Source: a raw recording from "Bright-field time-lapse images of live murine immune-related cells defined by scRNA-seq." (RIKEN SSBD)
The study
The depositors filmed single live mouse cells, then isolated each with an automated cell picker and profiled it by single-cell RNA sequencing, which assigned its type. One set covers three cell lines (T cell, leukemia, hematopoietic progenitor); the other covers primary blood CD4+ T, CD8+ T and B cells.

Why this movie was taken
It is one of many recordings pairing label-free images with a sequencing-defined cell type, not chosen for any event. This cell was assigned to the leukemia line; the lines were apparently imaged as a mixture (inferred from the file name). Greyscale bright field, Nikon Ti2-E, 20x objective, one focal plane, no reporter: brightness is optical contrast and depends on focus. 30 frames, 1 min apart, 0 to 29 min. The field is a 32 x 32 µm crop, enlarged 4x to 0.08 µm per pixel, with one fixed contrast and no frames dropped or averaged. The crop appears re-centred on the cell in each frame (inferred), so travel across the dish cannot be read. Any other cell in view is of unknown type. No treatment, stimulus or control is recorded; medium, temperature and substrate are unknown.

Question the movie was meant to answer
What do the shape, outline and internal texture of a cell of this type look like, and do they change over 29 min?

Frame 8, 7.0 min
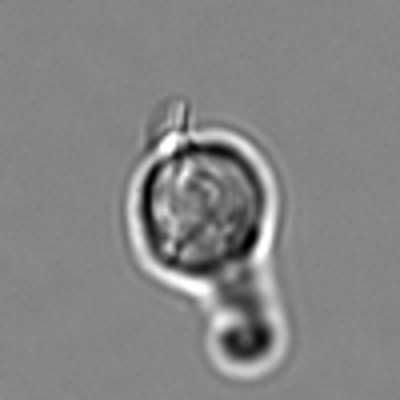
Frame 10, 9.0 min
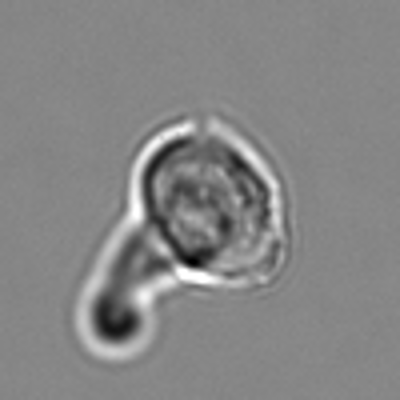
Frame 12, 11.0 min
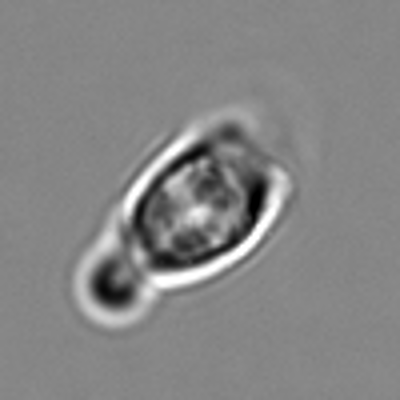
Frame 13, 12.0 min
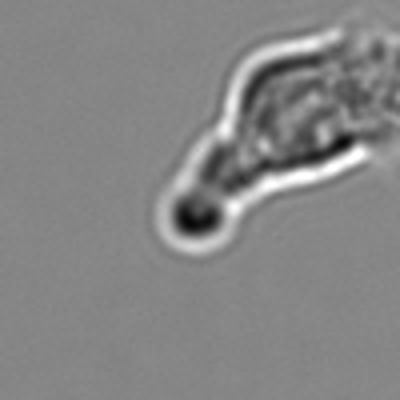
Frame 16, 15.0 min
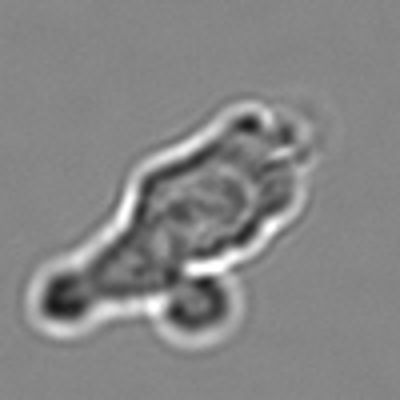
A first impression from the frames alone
The cell turns almost a full circle in one sense over about 23 min. The notes treat each reorientation separately, but together they add up. From 6 min to 29 min the knob's bearing runs clockwise (as displayed) through nearly 360 degrees by eye, averaging about 15 degrees per minute, with only small back-steps of about 10 degrees or less. The fronts also work round in the same overall sense, with larger back-steps (for example 10-11 and 18-19 min). The tail turned the other way before this (0-6 min), so the bias begins or reverses near 6-7 min. A cell choosing fronts at random need not turn so steadily. Inference: the cell may be steering in a loop or turning on the spot, perhaps through a left-right bias in its polarity machinery; handed polarisation has been described in other cultured cells, including neutrophil-like ones. One cell and one long turn could also be a persistent random walk, or passive rotation by flow. Re-centring hides the path, and optics may mirror the handedness.

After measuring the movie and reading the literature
Tailed leukemia cell turns clockwise while crawling a loop
In one of three tailed, crawling mouse leukemia cells examined, the tail swung clockwise through almost a full circle in 23 minutes; the dish background shows that the cell was not spinning on the spot but crawling a loop about 61 by 36 micrometres, which a few same-way turns by chance could produce.

A crawling white blood cell usually has a ruffling front and a knobbed tail. In this one leukemia-line cell the first reader noticed the tail going steadily round. That is right. The tail bearing advances 346 degrees clockwise between 6 and 29 minutes, with 19 of 23 one-minute steps clockwise and no backward step over 11 degrees. Before 6 minutes it went the other way, although one large early step is ambiguous because the cell was forked.

The reader thought that re-centring had hidden the path. It can be recovered. Faint fixed texture in the background lines up between frames by translation alone: 204 of 211 frame pairs agree, and late frames match early ones directly. The cell was not turning on the spot. It crawled at about 7 micrometres per minute round a loop of about 61 by 36 micrometres, ending 7.5 micrometres from its first position. The loop survives removal of the weakest frames. The knob travelled 124 micrometres, so it was not an anchor, and cropping did not rotate the cell.

The path is less regular than the tail. Heading makes a few large turns, with one counterclockwise turn of 109 degrees; over the whole movie 9 of 15 turns are clockwise, and randomised turns give as large an excursion more than half the time (p=0.56). Body movement accounts for the rotation, and movement of the knob partly undoes it, as a trailing tail should. I could not show that the front turns first: heading in one minute predicts the next tail step only weakly (r=0.31, p=0.19).

Is there a turning bias? Two of two sister cells with tails kept them within 31 and 45 degrees. For the tail, independent steps give p=0.010, but allowing for persistence of direction gives about 0.09-0.28. Near-closure of the loop is rare in shuffled walks (p=0.005), but was tested after it was seen. As this cell was picked for its appearance, chance same-way turning is the likelier reading; a temporary turning state remains possible. Fixed handedness is unsupported. Causes are untested.

The record does not mention movement and no paper was found. Full circles in unguided amoebae, with equal left and right turns, are described in PMC2358978, and neutrophils' U-turns in PMC8595366. This is a well-measured but ordinary case. Tracking many cells in uncropped recordings would decide whether turning sense outlasts chance.

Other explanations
1. Temporary turning state of this cell (front or rear asymmetry lasting about 20 min, either hand). For: 19 of 23 tail steps clockwise; movement clockwise of the tail axis in 89% of fast steps, frames 7-30; loop nearly closes. Against: 109 deg counterclockwise heading turn around 10-12 min; heading turns 9 of 15 clockwise, no positive lag-1; the first 6 min go the other way. About 20%.

2. Fixed handed bias of the cell line. Against: 2 of 2 sister cells show net +15 and +44 deg only, within their scatter; this cell turned the opposite way first; mirroring by the optics unknown. About 3%.

3. External guidance (attractant, unseen neighbour, wall). No neighbour is seen in the crops; no gradient is recorded; not testable outside the crop. About 5%.

4. Turning on the spot, or pivoting round an anchored knob. Excluded as the main account: body and knob both travel. Brief pivots of 1-3 min, when the knob moves only 1-3 um (frames 21-23), are possible within the loop.

5. Passive rotation or flow. No inert neighbour to test in this movie; a uniform flow cannot carry a cell round a closed loop; non-motile cells on other plates stay within 0.7 um net. About 1%.

6. Artefact of cropping, rotation or processing. Translation alone registers the background, so the crop is not rotated; bearings do not depend on crop centring; no frames were averaged or dropped (record). Below 1%. One-minute sampling could still hide turns the other way between frames.

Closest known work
NEAREST, opened by passages: PMC2358978, isolated Dictyostelium and Polysphondylium without signals; cumulative direction angle is tracked, circling that adds or subtracts 2 pi is described, long persistence, equal left and right turns, successive turns tending to alternate. Same: unguided amoeboid crawling in which full circles occur without a handed bias. Differs: species; tail bearing not measured in the passages read. Left as new: one mouse leukemia-line example with the tail bearing measured, nothing in mechanism.

PMC8595366 (opened by passages): polarized neutrophils often steer their existing front through a U-turn rather than repolarizing. Differs: chemoattractant or optogenetic input, no spontaneous loop in the passages read.

PMC5705165 (opened by passages): keratocyte-type model with straight and circular steady trajectories. Differs: model of lamellipodial cells.

PMC9763939 (opened by passages): uropod-bearing amoeboid migration of leukemic B-cell lines. Differs: confinement, chemokine; no turning sense in the passages read.

PMC2808253 (abstract only): microtubules needed for a stable uropod and persistence in T cells.

PMC6527183 (opened, no match for neutrophil terms) and PMC10942803 (abstract): chirality of endothelial and myoblast cells. The first reader's neutrophil-like handedness lead was not found.

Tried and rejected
Darkest-spot knob finder: wrong in frames 6, 11, 12 and 28, replaced by seeded minima. Farthest-point tail finder: fails on the main movie, its numbers are not used; seeded bearings for the two sister cells used instead. Pairwise registration within +/-40 px: several weak pairs, replaced by an all-pairs robust solution. Front-leads-tail as a shown result: dropped, since the independent test was weak. The path of plate13_19 has implausible jumps around frames 10-12 and is not used. All ten searches used; handed neutrophil paper not found.

